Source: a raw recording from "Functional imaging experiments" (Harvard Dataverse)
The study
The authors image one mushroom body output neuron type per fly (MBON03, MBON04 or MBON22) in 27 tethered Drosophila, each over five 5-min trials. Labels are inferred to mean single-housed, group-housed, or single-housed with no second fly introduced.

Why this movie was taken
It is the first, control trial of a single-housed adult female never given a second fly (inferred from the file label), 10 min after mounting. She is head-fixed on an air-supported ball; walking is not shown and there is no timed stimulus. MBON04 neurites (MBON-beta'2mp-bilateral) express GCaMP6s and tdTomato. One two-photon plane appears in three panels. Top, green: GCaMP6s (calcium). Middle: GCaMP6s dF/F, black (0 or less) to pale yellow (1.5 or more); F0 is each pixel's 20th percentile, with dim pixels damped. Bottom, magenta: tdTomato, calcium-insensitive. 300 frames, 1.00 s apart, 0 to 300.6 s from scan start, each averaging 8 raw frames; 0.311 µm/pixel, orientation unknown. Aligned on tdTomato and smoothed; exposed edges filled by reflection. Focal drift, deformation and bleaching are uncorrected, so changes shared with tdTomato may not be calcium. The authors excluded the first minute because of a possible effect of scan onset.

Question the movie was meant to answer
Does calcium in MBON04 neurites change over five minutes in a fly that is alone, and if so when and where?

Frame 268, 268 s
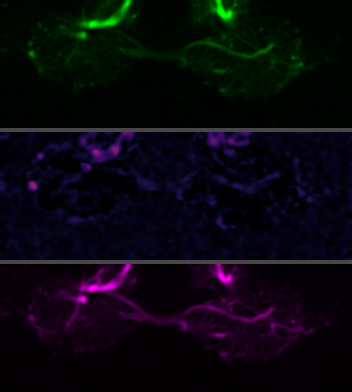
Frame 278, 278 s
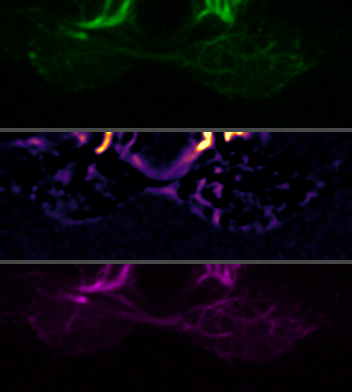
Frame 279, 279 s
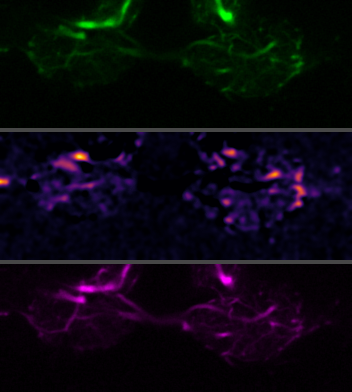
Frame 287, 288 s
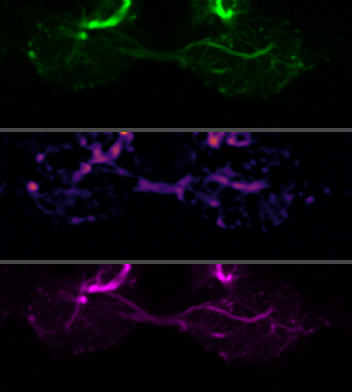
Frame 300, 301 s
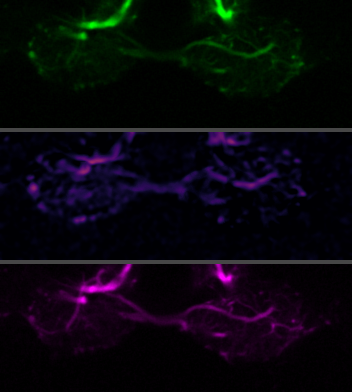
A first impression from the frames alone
Large brain displacement, a stray-light step and an MBON04 calcium rise occur together twice, possibly a movement-linked exit from the quiet state. Seen: the arc that comes into focus only at extreme displacement is clear at 257 s and strongest at 278 s. At 257-258 s stray light steps up and a small bilateral rise follows, peaking at 262 s. At 278-279 s the brain swings through its largest excursion, a clear bilateral rise is present at 279 s, and stray light drops at 280-283 s. At 230 s the arc is faint and no arbor rise follows. Rise size therefore goes with displacement size in three cases (faint and none, strong and small, strongest and large). Inference: a vigorous body movement may accompany or trigger the change from low to raised MBON04 output, or a common arousal signal may drive both. Earlier rises (44, 90, 121, 163 s) had no such visible arc, so large movement is not required. With so few events this could be chance.

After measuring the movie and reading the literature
Brain jolts do not reliably precede MBON04 calcium rises
In one fly, two large brain movements did coincide with real calcium rises in a memory-output neuron, but across 113 such movements in five recordings there was no reliable rise afterwards, and slow brain shifting was instead usually strongest while the neuron was quiet.

What could not be tested comes first: no walking or body record could be aligned with calcium, and all five trials are one fly. Behaviour, arousal and cause are therefore inferred.

The first reader saw two calcium rises, near 257 and 278 s, together with large brain displacement and a stray-light change, and suggested a movement-linked exit from a quiet state. Both rises are real. The arc also brightens in tdTomato, so tissue moved. Stray light is nearly uniform across tdTomato, and the pixel slope of GCaMP6s on tdTomato, which ignores a uniform offset, rises in both arbors; depth matching keeps the rises. The averaging to 1 s hides which came first at 278.

The rule does not hold. Of the five strongest arcs, two have a clear rise, one (23 s, in the excluded first minute) a small one, and 230 and 273 s none. Arc size does not significantly predict the change. Over 113 displacements in five trials the mean change is 0.010, p=0.07, which is weakly in the predicted direction.

Slow displacement instead goes with low calcium. It is weaker after than before 19 of 23 rises, and amplitude and slope correlate negatively in five of five trials, strongly in two (-0.97, -0.96), moderately in two (-0.65, -0.74) and hardly in the 1-h trial (-0.18). The relation is beyond phase surrogates when pooled, and remains without the two strongest trials (-0.52, p=0.018). Depth matching keeps its sign in five of five trials.

Results against this reading: falls do not show the reverse (6 of 15); the first half of the main movie gives +0.49; tdTomato brightness also correlates with the slope in two trials (0.49, 0.41); and each trial has only 3 to 9 state crossings. Rigid alignment of one plane leaves focus changes, and matching on tdTomato components can only partly remove them.

I infer, at about 55%, a common state change. Stray-light steps, perhaps posture, coincide with larger calcium changes (p=0.0015, 21 steps, threshold chosen afterwards). The nearest paper opened reports fly-brain activity rising with walk; activating a group that includes this neuron reduces sleep and dopamine input excites that group. What remains as possibly new is the slow displacement tied to low MBON04 calcium, in one fly, with its source unknown. The record does not describe it; the paper was not found. The decisive test is treadmill and video aligned to displacement and offset-insensitive ratio in all MBON04 flies.

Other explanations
1. Movement triggers the rise (about 12%). For: 257, 278, a small rise after 23, and a non-significant positive pooled mean (+0.010, p=0.07). Against: 230 and 273; only 2 of 5 arcs clear; rises at 90 and 163 s with ordinary displacement.

2. Chance meeting of frequent displacements with two rises (about 20%). For: base rate and n=2. Against: 278 is the largest arc of the movie and the rise starts in that frame.

3. Stray light or focus fakes the two rises (about 5%). Against: offset-insensitive slope and depth matching both keep them; green gain is arbor-shaped, tdTomato gain nearly flat. For: ratio varies with depth in some quiet periods (r to -0.51), so sizes are approximate.

4. Imaging or processing makes the rhythm-calcium relation (about 8%). For: tdTomato brightness also correlates with the slope in trials 1 and 4. Against: depth matching keeps it in 5 of 5 trials, though only +0.025 in the 1-h trial.

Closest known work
Nearest: PMC10168698 (passages opened). Whole-brain activity, including glutamatergic neurons, rises with spontaneous walk, mostly at or after onset. Same: spontaneous activity rising with behaviour. Differs: no MBON04-specific result or slow brain-displacement rhythm in passages read. Left as possibly new: the inverse relation between slow displacement and MBON04 calcium, in one fly.

PMC4273436 (passages opened): activating glutamatergic MBONs, a group including MBON-beta'2mp_bilateral, suppresses sleep. Differs: stimulation of mixed lines.

PMC4637407 (passages opened): dopamine neurons excite MBON-gamma5beta'2a/beta'2mp/beta'2mp_bilateral; wake-promoting. Differs: evoked calcium.

PMC13739268 (opening and references only): heartbeat and locomotion linked in tethered flies; cites heartbeat reversal in resting blowflies. A lead only.

PMC12214772 (passages opened): brain motion confounds larval imaging; no matching result in passages read.

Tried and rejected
Simple background subtraction: background is clipped at zero; replaced by censored estimate and pixel slope. Fixed-ROI arc brightness: contaminated by stray light; replaced by arc minus void. Depth-matched change at 273 was +0.094 and at 23 was -0.035, but the 30-s pre windows span a low state and the decaying scan-onset signal respectively; short windows give about 0 and +0.03. My first draft said no clear rise followed 23 s; the local window shows a small one, so this is corrected. Stray-light step sign: no consistent direction. The 60-s spectral peak in the 1-h trial is not a usable rhythm. Alternative displacement measures: frame-step and PC-speed versions give r from -0.25 to -0.88 over all trials and windows; always negative, often weaker than the bandpassed one, but stronger in the 1-h trial (to -0.68). One script failed on a syntax error.

